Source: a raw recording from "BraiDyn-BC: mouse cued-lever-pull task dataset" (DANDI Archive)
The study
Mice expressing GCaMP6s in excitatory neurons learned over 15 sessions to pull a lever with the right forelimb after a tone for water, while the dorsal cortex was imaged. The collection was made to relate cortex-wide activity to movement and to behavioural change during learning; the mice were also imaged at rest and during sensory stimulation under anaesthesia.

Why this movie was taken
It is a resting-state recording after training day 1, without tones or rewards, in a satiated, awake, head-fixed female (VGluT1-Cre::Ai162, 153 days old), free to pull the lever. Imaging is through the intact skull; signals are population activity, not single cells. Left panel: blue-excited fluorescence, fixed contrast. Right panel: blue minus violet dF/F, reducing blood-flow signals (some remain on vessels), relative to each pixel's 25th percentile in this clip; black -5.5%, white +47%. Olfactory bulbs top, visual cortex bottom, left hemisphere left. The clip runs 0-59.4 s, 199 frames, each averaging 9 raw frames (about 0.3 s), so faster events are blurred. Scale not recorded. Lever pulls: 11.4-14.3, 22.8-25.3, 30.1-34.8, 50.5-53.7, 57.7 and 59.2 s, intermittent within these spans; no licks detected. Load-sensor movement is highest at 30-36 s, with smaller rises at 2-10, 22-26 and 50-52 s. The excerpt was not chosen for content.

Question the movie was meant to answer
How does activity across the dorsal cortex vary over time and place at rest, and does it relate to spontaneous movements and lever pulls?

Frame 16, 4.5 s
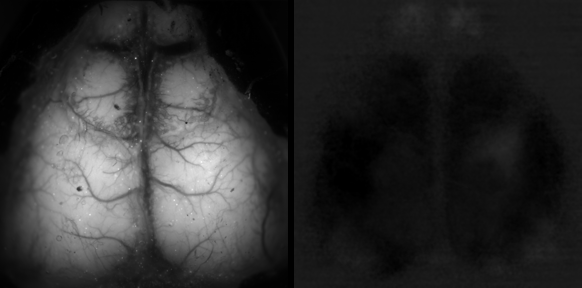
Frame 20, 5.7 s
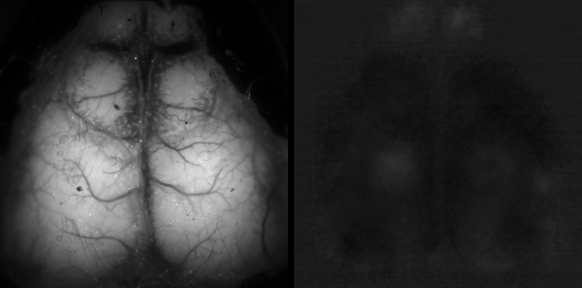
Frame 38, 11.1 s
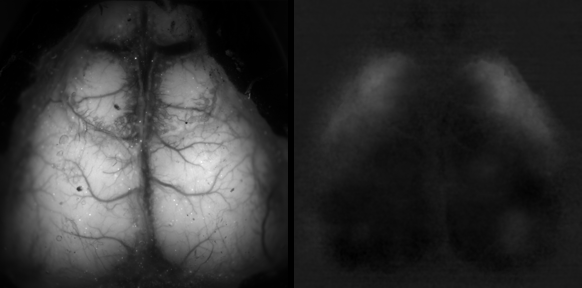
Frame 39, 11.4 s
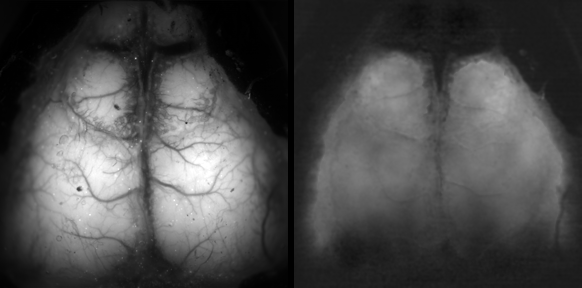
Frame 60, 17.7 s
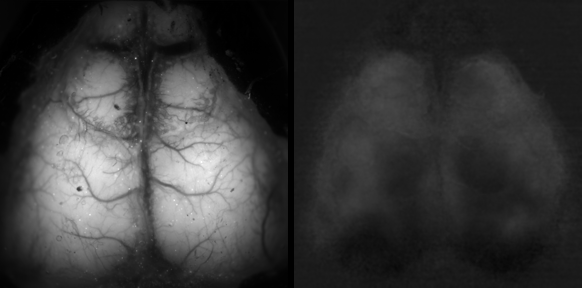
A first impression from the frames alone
Brief, bilateral surges that could be interictal-like or an extreme form of normal resting activity. Frames: both hemispheres brighten almost together, usually within one or two frames, 14 times in a minute; the strongest surges also brighten the raw fluorescence. Known: interictal-like events of similar size, spread and rate occur in some GCaMP6 lines (PMC5604087), though not in the Slc17a7-Cre;Ai95 mice examined there. Inference: the varied weighting, the single-area visual lead at 46.8 s and the slow build-up at 55.8-57.6 s argue against one stereotyped discharge, but calcium alone cannot decide. The answer affects how resting activity in this line is read.

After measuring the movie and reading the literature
Whole-cortex calcium flashes in a resting mouse
While one mouse rested, nearly its whole cortical surface flashed at once about 14 times in a minute, a pattern that resembles the seizure-like flashes known from some calcium-sensor mouse lines but could also be natural resting activity, and calcium imaging alone cannot tell which.

Cause is untested: there is no LFP, EEG, pupil or 30 Hz trace here. What is seen is that in one resting mouse nearly the whole dorsal cortex lights up briefly 13 times, with a 14th rise cut off by the clip end. Each surge adds 11-29% to the cortex mean and lasts 0.55-0.82 s at half height. In 11 of 13, at least 94% of cortex makes its largest rise within one 0.3 s frame. The raw fluorescence shows all 13; motion, repeated frames and lamp changes are excluded. Observation confirmed.

Surges form a separate group: no brief peak lies between 2.3% and 11.1%. Prominence against width is how Steinmetz et al. displayed interictal-like events, which exceed 10% dF/F, recur at 0.1-0.5 Hz, are bilateral and usually antero-lateral. The first reader cited the negative Slc17a7-Cre;Ai95 mice but missed the positive Slc17a7-Cre;Camk2a-tTA;Ai93 mouse (1/5), closer to Ai162 because that reporter carries tTA2. The grouping has limits. It survives another baseline, but not 0.6 s averaging, and it is partly filled in single regions outside frontal cortex. Some long transients reach levels of 13-15%, as high as the smaller surges.

The maps are not one stereotype: an anterior/lateral, visual-sparing family recurs (r 0.69-0.91), others are visual-weighted, one follows a visual lead and one a plateau. Scaled to each mouse's range, two of three other resting mice show graded versions (10 and 5) and the third none; the two task clips have none, or 1 and 2 with a looser width limit. These points favour normal resting states. Against that reading, low movement does not significantly predict surges in any movie, one mouse was quiet for 54 s without a surge, and this mouse has none in quiet 38-43 s. Lever pulls do not explain them either (4 of 13, p 0.28).

The source paper states that its animals showed no aberrant short, large events, citing Fig. S2a,b, which I could not see. By the published widefield signature this clip sits uneasily with that statement, but whether the check covered this animal at rest is unknown. Daigle 2018 could not be opened.

Verdict: signature present in one mouse, cause open. I put 47% on unusually large physiological resting states, 45% on interictal-like activity of the known kind, the rest on movement or artefact. The 30 Hz recordings of this mouse with pupil, across rest and task, would sharpen this; LFP would decide it.

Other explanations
1. Aberrant interictal-like events (Steinmetz type), about 45%. For: >10% dF/F, brief, about 0.2 Hz, bilateral, a distinct cluster in the mean trace, clearest in frontal traces; at least 5 of 13 anterior/lateral and visual-sparing, the published topography. Ai162 carries tTA2, and Slc17a7-Cre;Camk2a-tTA;Ai93 was positive in 1 of 5; the first reader cited only the negative Ai95 mice. No doxycycline in the Methods passages found. Against: published events are stereotyped within a recording, these vary; the gap vanishes at 0.6 s averaging and is filled in some regions; the authors report none. Decisive test, LFP, cannot be run.
2. Movement- or lever-driven, about 6%. 4 of 13 within 0.45 s of a pull onset against 2.8 by chance, p 0.28; strongest movement gives sustained activity, not surges.
3. Haemodynamic, illumination or motion artefact, under 2%.
1 and the committed reading may both contribute.

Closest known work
PMC5604087 (Steinmetz 2017; opened), nearest. Same: >10% widefield dF/F, brief, 0.1-0.5 Hz, bilateral, separate prominence/width cluster, usually antero-lateral. Differs: mostly Emx1-Cre;tTA;Ai93, Ai162 not in its Table 2, stereotyped within a recording, LFP support. It lists Slc17a7-Cre;Camk2a-tTA;Ai93 1/5 positive and Slc17a7-Cre;Ai95 0/7 (LFP 0/1). Left as new: the same widefield signature in one VGluT1-Cre;Ai162 mouse, cause unproved.
PMC5401891 (Shimaoka 2017; opened in passages): global wave events in >=50% of cortex, several motifs; voltage imaging in recovery from anaesthesia, 2.35 Hz.
PMC12307678 (source; opened): reports absence in these animals.
PMC6086366 (Daigle 2018): could not be opened; may already report on Ai162.

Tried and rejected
Motion, repeated frames, saturation, illumination. Lever coupling (p 0.28). Dependence on low movement: unsupported in all three movies with surges, and 54 s of quiet in rec_16130913 without any; with all 13 events p was 0.07. One stereotyped map. Absolute dF/F as comparable across mice: after scaling rec_16130994 also has surges. The size gap as general: it fails at 0.6 s averaging and in some regions. A check stopped on a script error after its main-movie output; the rest was rerun as a check. Task clips as clean negatives: 1 and 2 scaled events when widths up to 1.5 s are allowed. Searches for aberrant activity in Ai162 found no report, titles and abstracts only.
Could processing have produced it? Subtraction and baseline choice, no: the raw panel shows all 13. The 9-frame averaging blurs and can only lower brief peaks, but it hides true width and propagation order. The one-minute excerpt may misstate the rate, and between-mouse differences rest on one minute each.

